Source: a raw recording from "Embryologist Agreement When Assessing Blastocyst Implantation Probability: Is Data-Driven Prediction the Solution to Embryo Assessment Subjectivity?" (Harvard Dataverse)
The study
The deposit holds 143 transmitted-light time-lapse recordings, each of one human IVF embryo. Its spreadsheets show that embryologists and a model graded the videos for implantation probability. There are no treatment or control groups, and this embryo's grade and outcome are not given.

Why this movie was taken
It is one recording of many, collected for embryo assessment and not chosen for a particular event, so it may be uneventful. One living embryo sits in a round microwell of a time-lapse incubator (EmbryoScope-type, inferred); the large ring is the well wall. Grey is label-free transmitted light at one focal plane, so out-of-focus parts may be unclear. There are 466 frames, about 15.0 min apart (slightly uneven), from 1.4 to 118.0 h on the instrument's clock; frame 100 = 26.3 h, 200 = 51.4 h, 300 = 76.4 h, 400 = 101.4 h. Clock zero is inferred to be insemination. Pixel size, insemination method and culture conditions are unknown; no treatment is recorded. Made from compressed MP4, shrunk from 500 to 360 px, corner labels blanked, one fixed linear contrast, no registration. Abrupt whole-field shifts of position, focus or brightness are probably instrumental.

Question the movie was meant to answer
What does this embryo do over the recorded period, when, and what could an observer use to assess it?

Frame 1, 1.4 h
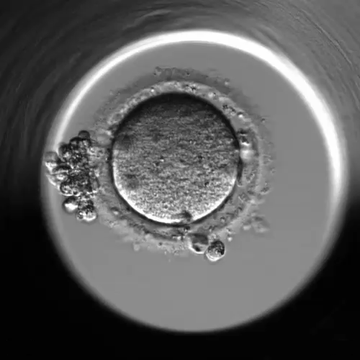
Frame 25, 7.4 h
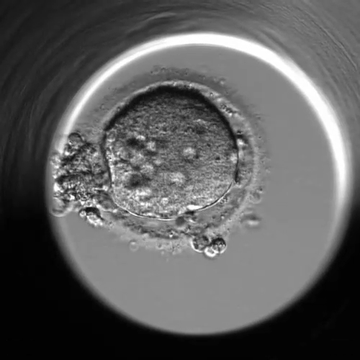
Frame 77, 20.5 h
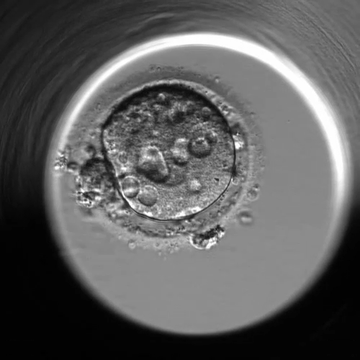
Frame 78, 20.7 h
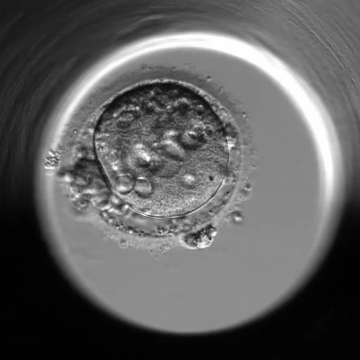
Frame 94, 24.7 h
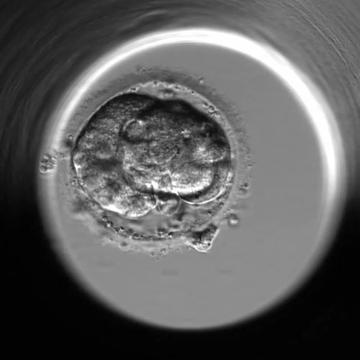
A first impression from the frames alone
The egg may swell as spheres form, then lose most of the sphere volume as the perivitelline space opens. Spheres are absent at 1.4 h and numerous by 11-15 h. The egg outline looks slightly larger at 7.4-14.7 h than at 1.4 h in both axes (a few percent in diameter, estimated by eye from the contact sheets). Fusion should conserve volume. Yet by 28 h one clear sphere of only about one seventh of the egg's width remains in focus, smaller than the fused body at 18 h. Over 21.2-27.5 h, wide gaps open above and below the embryo inside the zona. The notes explain the falling sphere count by fusion alone. A further guess is a cycle of fluid uptake followed by discharge (exocytosis) into the perivitelline space around mitotic entry. Rounding, cleavage geometry and spheres leaving the focal plane could mimic this.

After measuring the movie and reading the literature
Egg bubbles merge; whole-egg swelling not shown
In one fertilised human egg that filled with bubbles, the egg did not measurably swell as the bubbles grew, and the gap above it opened only as it divided; of four bubbles followed before division, two seemed to collapse or shrink, one barely changed and one looked larger, so loss of bubble fluid to the outside is not shown.

The test most needed, following fluid in three dimensions into and out of the spheres, cannot be run on one label-free plane, so uptake and discharge remain untested as mechanisms. What can be tested is whether egg size, sphere loss and gap opening go together in this one egg. They mostly do not.

Egg size. The outline is smaller in the first three frames (13,631 px²) than later (about 14,050 from frame 15), so the reader's eye was right about a few percent. The step comes by frames 4-5, before clear spheres (about frame 17). Across frames 31-77, while spheres enlarge and fuse, area is flat or slightly falling. Changing the edge definition shifts area by as much as the step, and 2 of 3 embryos without such spheres swing by a similar amount. Spheres amount to only 2-3% of egg volume, so even full external filling would widen the egg about 1%: the flat area does not disprove a small uptake, but the early step is not evidence for one.

Sphere loss. Hand-circled, in-focus volume falls from 36,000 px³ (frames 70-77) to 17,000 (frame 88), before cleavage. Of four spheres followed, one flattens to a slit within 45 minutes and one dwindles near the membrane; the large one changes little by automatic fit (16 to about 13.5-15 px), and one looks larger (4.5 to 5-9 px). The fit was unstable for the dwindling sphere. A field jump with altered texture at frame 78, though without any change in scale, means that a single focal plane could produce much of the loss. Some collapse is plausible because flattening continues after the jump beside spheres that stay sharp. No sphere was seen opening outward.

Gap. The egg top stays near y 84-86 until frame 88, then drops with the furrow to 99 at frame 95. It therefore follows division rather than sphere loss. Among controls the same drop is clear in RYPE, slight in FLJW and absent in DYYX, so it is not general and probably depends on division plane (inference).

Against my reading: egg area falls about 4% over frames 77-88, alongside sphere loss. Ooplasm contraction by pronuclear fading is, however, published in ordinary human embryos (PMC10538025), and FLJW falls about 3% without such spheres.

The uptake-and-discharge cycle is not supported. What remains is one egg whose vacuole-like spheres merge and perhaps partly collapse before cleavage. Vacuoles and their perivitelline-fluid origin are already discussed (PMC9627164); the source record does not address this, and the source paper could not be opened. A z-stack through the last three hours before division would separate collapse from defocus.

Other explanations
A. Uptake then exocytosis into the perivitelline space (first reader): about 10%. For: in-focus sphere volume falls 36,000 to 17,000 px³ and egg area falls about 4% before cleavage; one dwindling sphere lies near the membrane. Against: no enlargement during sphere growth (though 2-3% by volume would be near the detection limit); no sphere seen opening outside; apparent egg volume loss (about 78,000 px³) is about four times the sphere loss; upper gap opens later.
B. In-focus loss is wholly spheres leaving the plane: about 35%. For: jump at frames 77/78, one sphere enlarges in view, large sphere nearly constant by fit, a second sphere is clear later. Against: slit-like flattening over frames 78-81 after the jump, with other spheres still sharp.
C. Some spheres lose fluid to the cytosol or fuse out of plane: about 30%, compatible with the best reading.
D. Supernumerary pronuclei or micronuclei: about 8%. For: timing near expected envelope breakdown. Against: no nucleolar bodies seen (clear in all 3 controls), spheres fuse, one persists through cleavage. B, C and D overlap with the best reading, so figures do not sum to 1.

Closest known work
Nearest, opened: PMC10538025: human time-lapse, ooplasm volume falls 15-20% and perivitelline volume rises from ICSI to pronuclear fading. Same: contraction and gap increase in ordinary embryos. Differs: no vacuoles in the passages returned.
PMC9627164 (opened): vacuoles on days 3-4; introduction describes them as containing perivitelline fluid, with abnormal endocytosis, injection damage or vesicle fusion proposed. Same: the fluid-origin idea and fusion. Differs: later stage, no volume budget.
PMC13518657 (opened in part): 5-pronuclei zygote, bears on rival D only.
PMC7022257 (not opened, abstract only): vacuoles among time-lapse defects in cat embryos. PMC2854989 (vacuolated oocytes after ICSI) unavailable.
Left as new: at most one example of spheres merging and possibly collapsing within a single human zygote before cleavage.

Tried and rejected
Gradient tracker drifted onto the zona; first ridge tracker drifted after the jump; replaced by hand-seeded keyframes, which are therefore not fully independent of my eye. First control segmentation had wrong centres, redone; those contours still run slightly outside the egg in places, and DYYX's late rise may include polar-body error. Scale change at frame 77/78 tested and rejected by well fit. Semi-automatic sphere radius: usable for the large sphere in most frames, unstable for the membrane-side sphere, and against shrinkage for the right-hand sphere. Cleavage-gap test in the controls came out clear in only 1 of 3. Not done: zona inner area, z-planes, repeat hand measurement, the remaining 139 recordings.

